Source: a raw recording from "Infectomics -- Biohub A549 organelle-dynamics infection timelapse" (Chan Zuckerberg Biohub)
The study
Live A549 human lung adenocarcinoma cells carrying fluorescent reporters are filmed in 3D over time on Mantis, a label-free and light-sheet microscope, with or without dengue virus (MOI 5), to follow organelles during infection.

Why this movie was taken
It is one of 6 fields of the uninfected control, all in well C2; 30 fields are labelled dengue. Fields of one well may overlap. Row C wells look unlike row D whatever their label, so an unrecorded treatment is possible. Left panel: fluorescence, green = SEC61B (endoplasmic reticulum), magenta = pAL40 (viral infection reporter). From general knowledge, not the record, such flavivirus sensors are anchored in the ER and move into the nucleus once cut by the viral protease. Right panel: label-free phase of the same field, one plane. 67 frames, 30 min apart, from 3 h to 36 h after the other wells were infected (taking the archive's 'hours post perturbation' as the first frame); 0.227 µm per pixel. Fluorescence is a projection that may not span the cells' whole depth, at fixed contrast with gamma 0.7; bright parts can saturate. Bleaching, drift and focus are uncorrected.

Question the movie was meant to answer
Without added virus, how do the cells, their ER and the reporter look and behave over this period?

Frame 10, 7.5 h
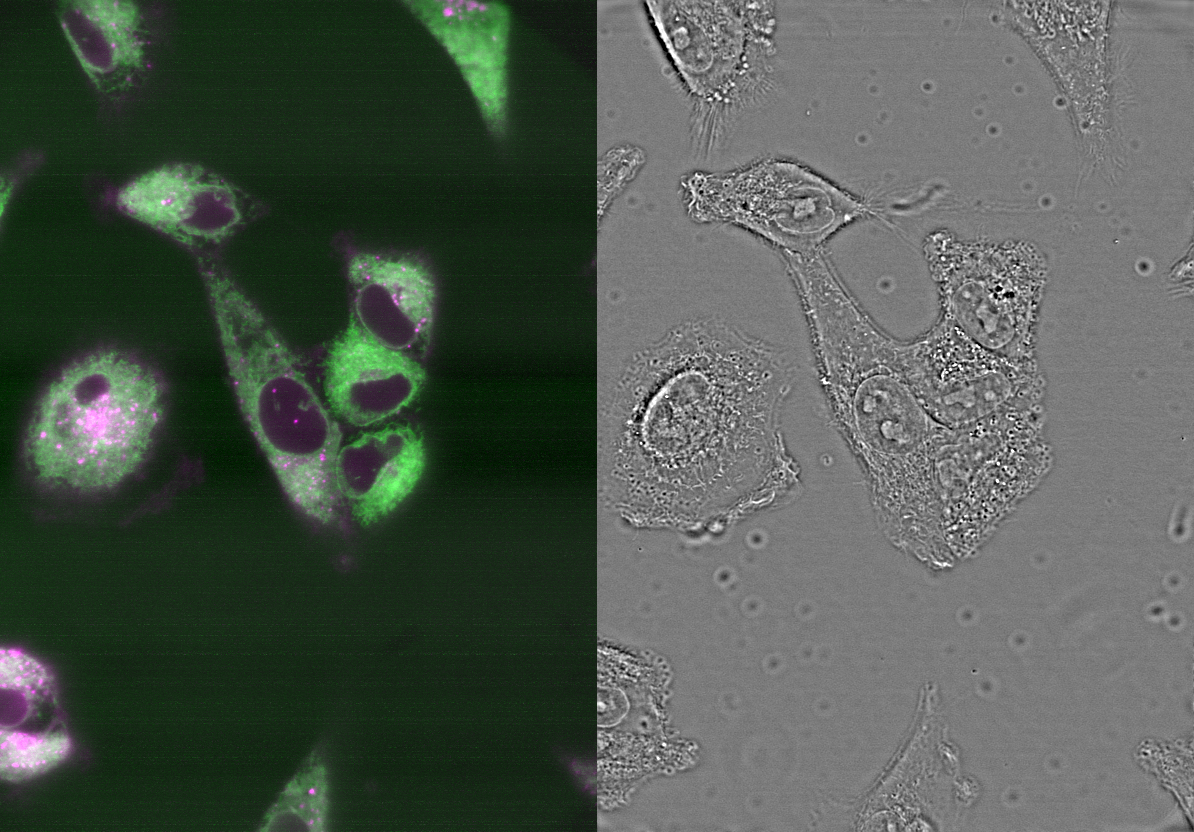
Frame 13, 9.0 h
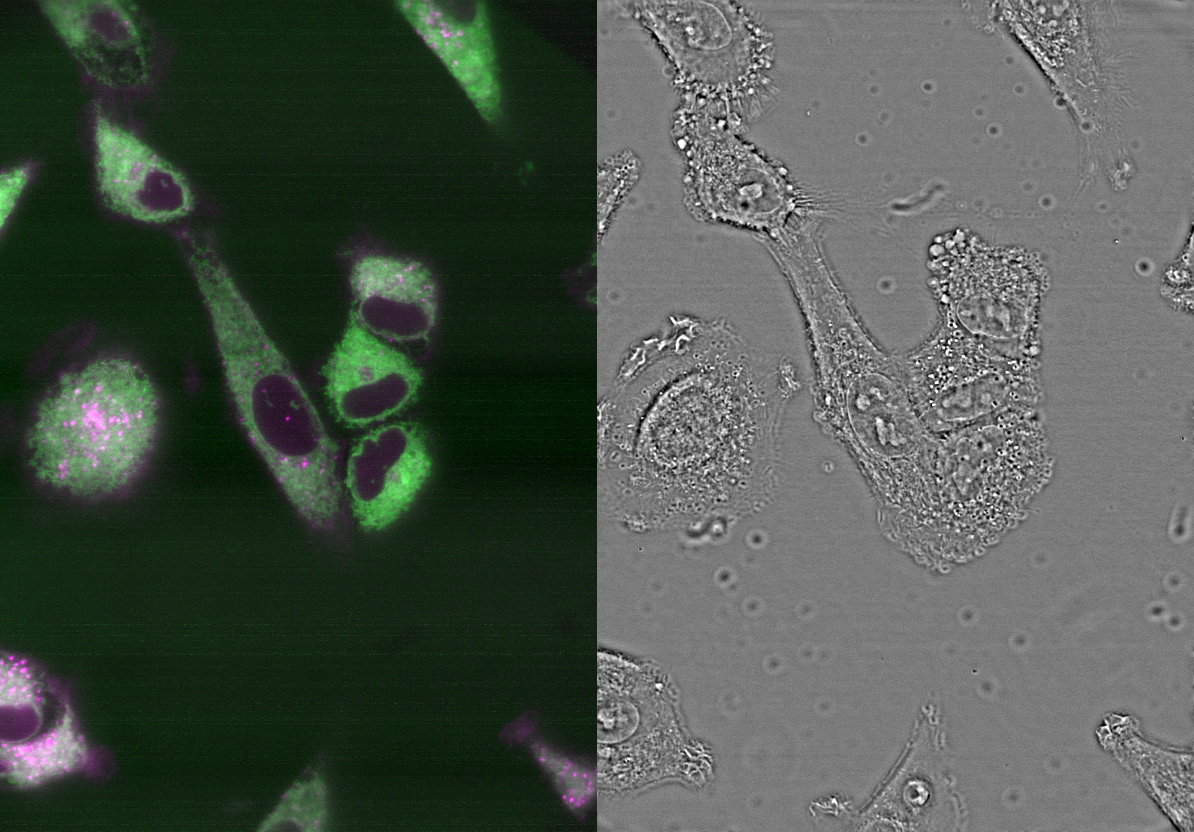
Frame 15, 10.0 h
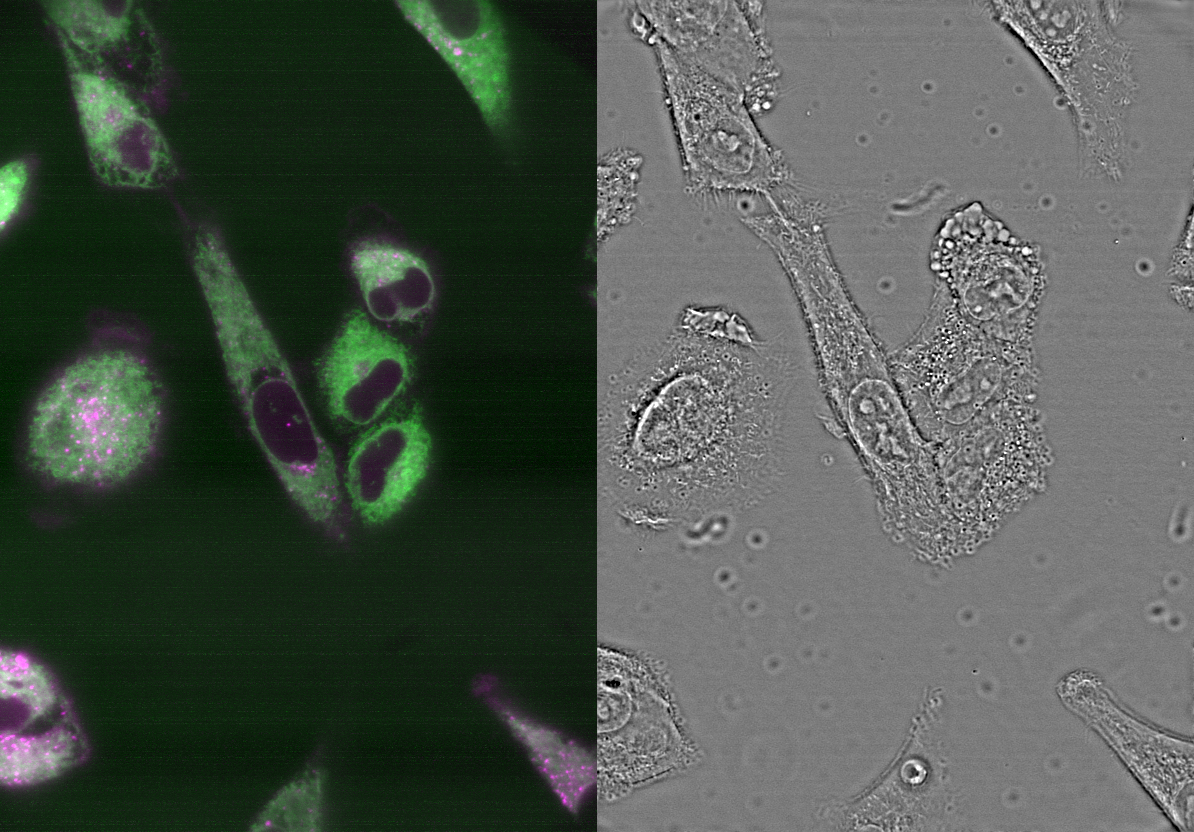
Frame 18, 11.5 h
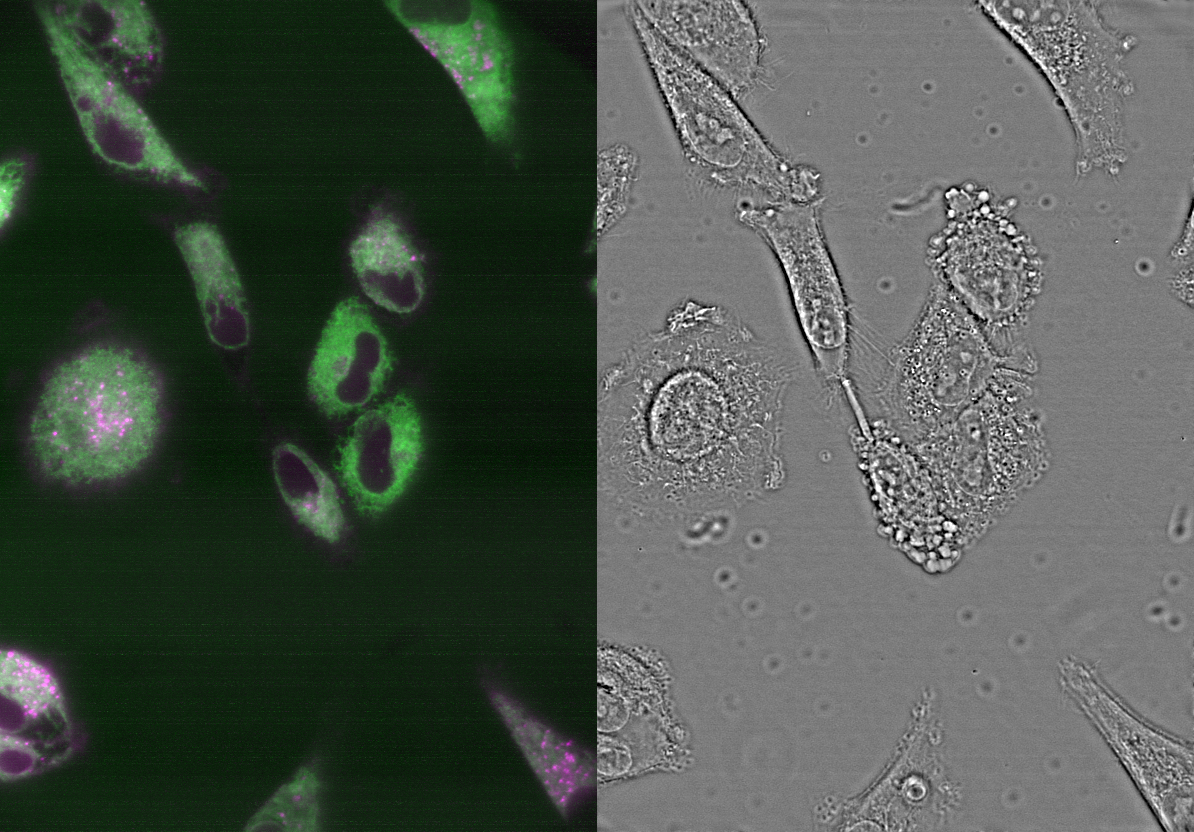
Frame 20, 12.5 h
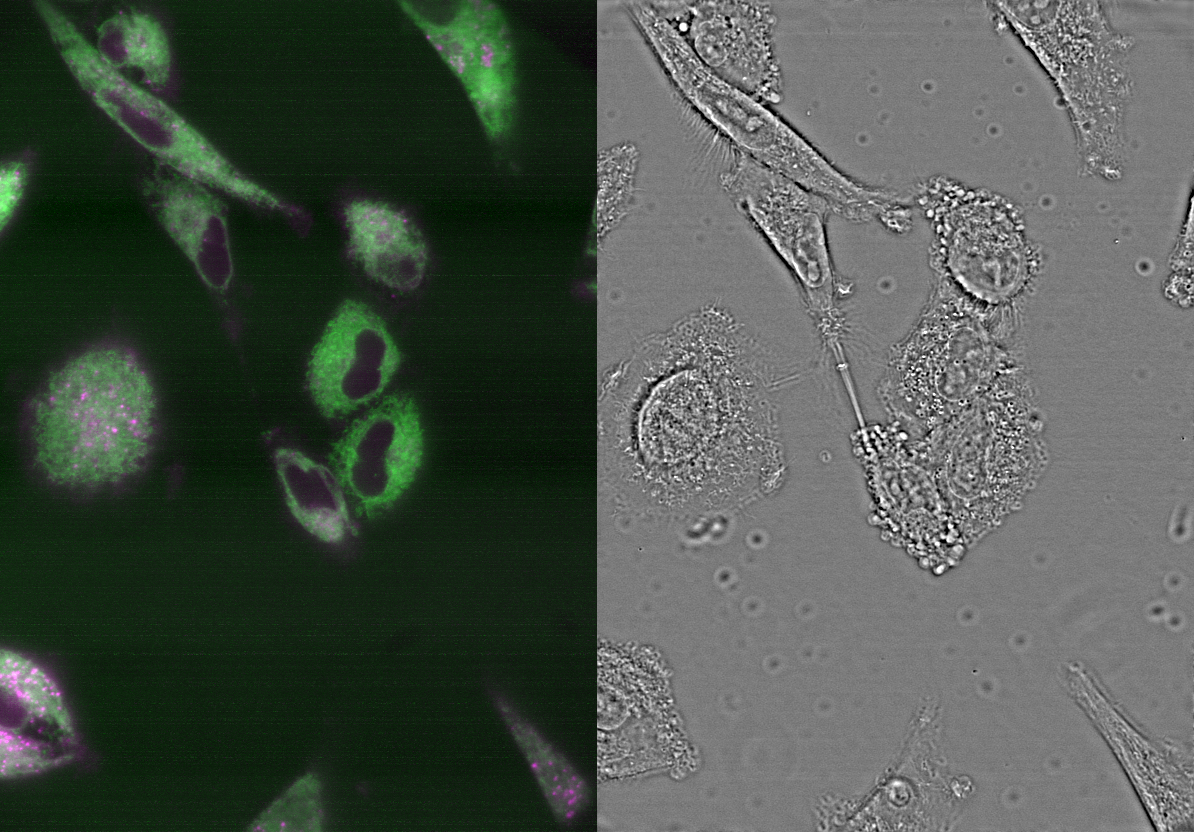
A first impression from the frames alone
A cell rounds up and blebs after its partner leaves, then spreads when that partner returns. Seen: following positions frame to frame, the blebbing cell met at 13-14 h looks like the same partner the migrating cell left by about 7.5 h, a link the notes do not state. The left-behind cell became compact and blebbing from about 8.5-9 h with a lobed nucleus, then lost its blebs and opened its ER within about an hour of renewed contact. After the two slid apart at about 17-18 h, one collapsed again. It respread at 20-21.5 h near the cell above. If tracking through the overlap is right, the cell that collapsed again is the same partner. Inference: contact, perhaps through cadherin adhesion or shared traction, may set cortical tension and spreading here, and the pair may be sisters. Coincidence or a damaged cell with periodic contractions would also fit.

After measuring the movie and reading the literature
Tracked cell changes shape, but contact not shown responsible
One lung cancer cell bubbled at its edge after its neighbour left and smoothed out when that same neighbour came back, but four other cells bubbled while touching a neighbour and one spread with no living neighbour touching it, so contact is not shown to control the shape.

What is missing comes first. Whether contact causes the change is untested: no block of adhesion and no tension readout exists here, and I did not align contact with shape over all cells. The one-cell test did not pass: circular-shift p = 0.057 raw, 0.171 after removing the trend.

The sequence the first reader saw is real, in one cell pair. The upper cell leaves at frames 9-10, lingers at the top left, elongates and returns to touch its former neighbour at frames 20-21. The nuclei remain distinct through the overlap, so the cell that collapses after the second separation is the same left-behind cell, by eye at 30-minute steps.

Details need correcting. Blebs begin at frames 10-11, about an hour earlier than stated, at the free corner where strands to the partner had been. ER area falls about 22%, part of which bleaching could give, while the footprint including blebs hardly changes. Blobs climb to 33-34, drop to 15 at frame 23, and are back to 28-32 by frames 27-29, before separation is complete. The second fall in area is larger, from about 328 to 150-200 µm², though lifting off the glass could exaggerate it. In the first episode the "abandoned" cell touched the daughter below throughout.

For a role of neighbours: blebbing followed 3 of 3 losses in two left-behind cells, this one twice and one in a dengue-labelled well, and the one return was followed by fewer blebs. Against it: four cells blebbed or stayed compact for hours in contact, three in this movie and one in an overlapping field, but all four had just divided, which weakens the comparison. The cell in the dengue-labelled well opened its ER and spread within about three hours with no living partner in contact, debris beside it; its blobs had begun to rise before the loss. So, in that one cell, contact was not needed for recovery. The full sequence recurred in 0 of 5 other movies.

The ordinary reading is reversible switching between blebbing and spread states as attachment and contractility vary. It is inferred, and rests on published cases: stem cells that stop blebbing attach and spread (PMC6414319), and carcinosarcoma cells switch with substrate adhesion (PMC3989058). What remains new is a single coincidence with a returning partner, for which my few searches found no precedent. The record says nothing on this and has no paper.

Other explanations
(1) Losing or pulling away from a neighbour is a mechanical trigger for blebbing, with recovery not needing contact: about 27%. For: 3 of 3 losses in two left-behind cells. Against: U2 still touched another cell in the first episode; D_4_0008 blobs rose before the loss; U2 blobs rose before the second separation was complete. The departing cell U1 is mixed: blebs at its tip are seen from frame 8, before separation, and continue afterwards, and after the second separation it spread.
(2) The reader's reading, contact sets spreading and suppresses blebs: about 10%. For: fewer blebs after U1 touches (1 of 1 return); U2 respreads beside another cell at frames 36-38. Against: four cells blebbing in contact; one spreading with no living partner in contact; p = 0.057 raw, 0.171 detrended. A sister-specific version is untestable, as no division linking U1 and U2 is filmed.
(3) Damage, light stress, an unrecorded row-C treatment, or image drift as main cause: about 8%. For: blob counts rise late in several cells. Against: does not by itself give the drop in U2 at frames 20-24.
Wrong tracking is unlikely, as the nuclei stay separate.

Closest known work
Nearest opened: PMC6414319 (passages): human embryonic stem cells bleb dynamically after passaging; when they stop they attach and spread, and laminin-integrin-FAK signalling speeds this. Same: reversible blebbing opposed to spreading. Differs: freshly plated stem cells, substrate rather than neighbour is the cue, no returning partner. Left as new: only one tracked A549 cell in which the change coincides with the same neighbour leaving and returning.
PMC3989058 (opened, passages): review; blebs come from cortical contractility, and Walker carcinosarcoma cells switch at once between blebs on low-adhesion and lamellipodia on high-adhesion patterns. Differs: substrate adhesion as the cue.
PMC7588466 (not opened, abstract only): E-cadherin confines blebs to the front of zebrafish germ cells. Differs: migration in vivo.
PMC4398973 (not opened, abstract opening): inter-cellular forces in hemocyte collision. Differs: repulsion, not bleb loss.
PMC7614879 (not opened, abstract opening): Ras alters post-mitotic respreading; relevant to the daughters that bleb.

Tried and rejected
Automatic outlines of U2 failed where it overlapped U1 and in some earlier frames; hand outlines were used for frames 23-32. In a check the footprint was 864-1074 µm² in frames 22-24, but those outlines border U1 and were not used. A fine bleb score responded to granules and was replaced by a coarser blob count: visibly blebbing M2 gives 23-42, the isolated cell 8-20. That count is imperfect: its 16 µm window takes in neighbours, and the less blebbing daughter beside M2 also rose, to 38. Window centres were moved by hand between frames 19 and 21 in C_2_0001 and between 22 and 24 in D_4_0008. Colour ratio as an identity check was inconclusive.

Image processing: the fluorescence projection may miss depth, so a cell rising off the glass can look smaller; bleaching with a fixed threshold can also shrink ER area and may explain part of the 22% fall. The second fall, over about 1.5 h, is too quick for bleaching. Phase is one plane, so blebs can leave focus, and 30-min steps miss fast bleb cycles. Blebs and their loss are visible in phase itself, so the sequence is not a product of the fluorescence projection.

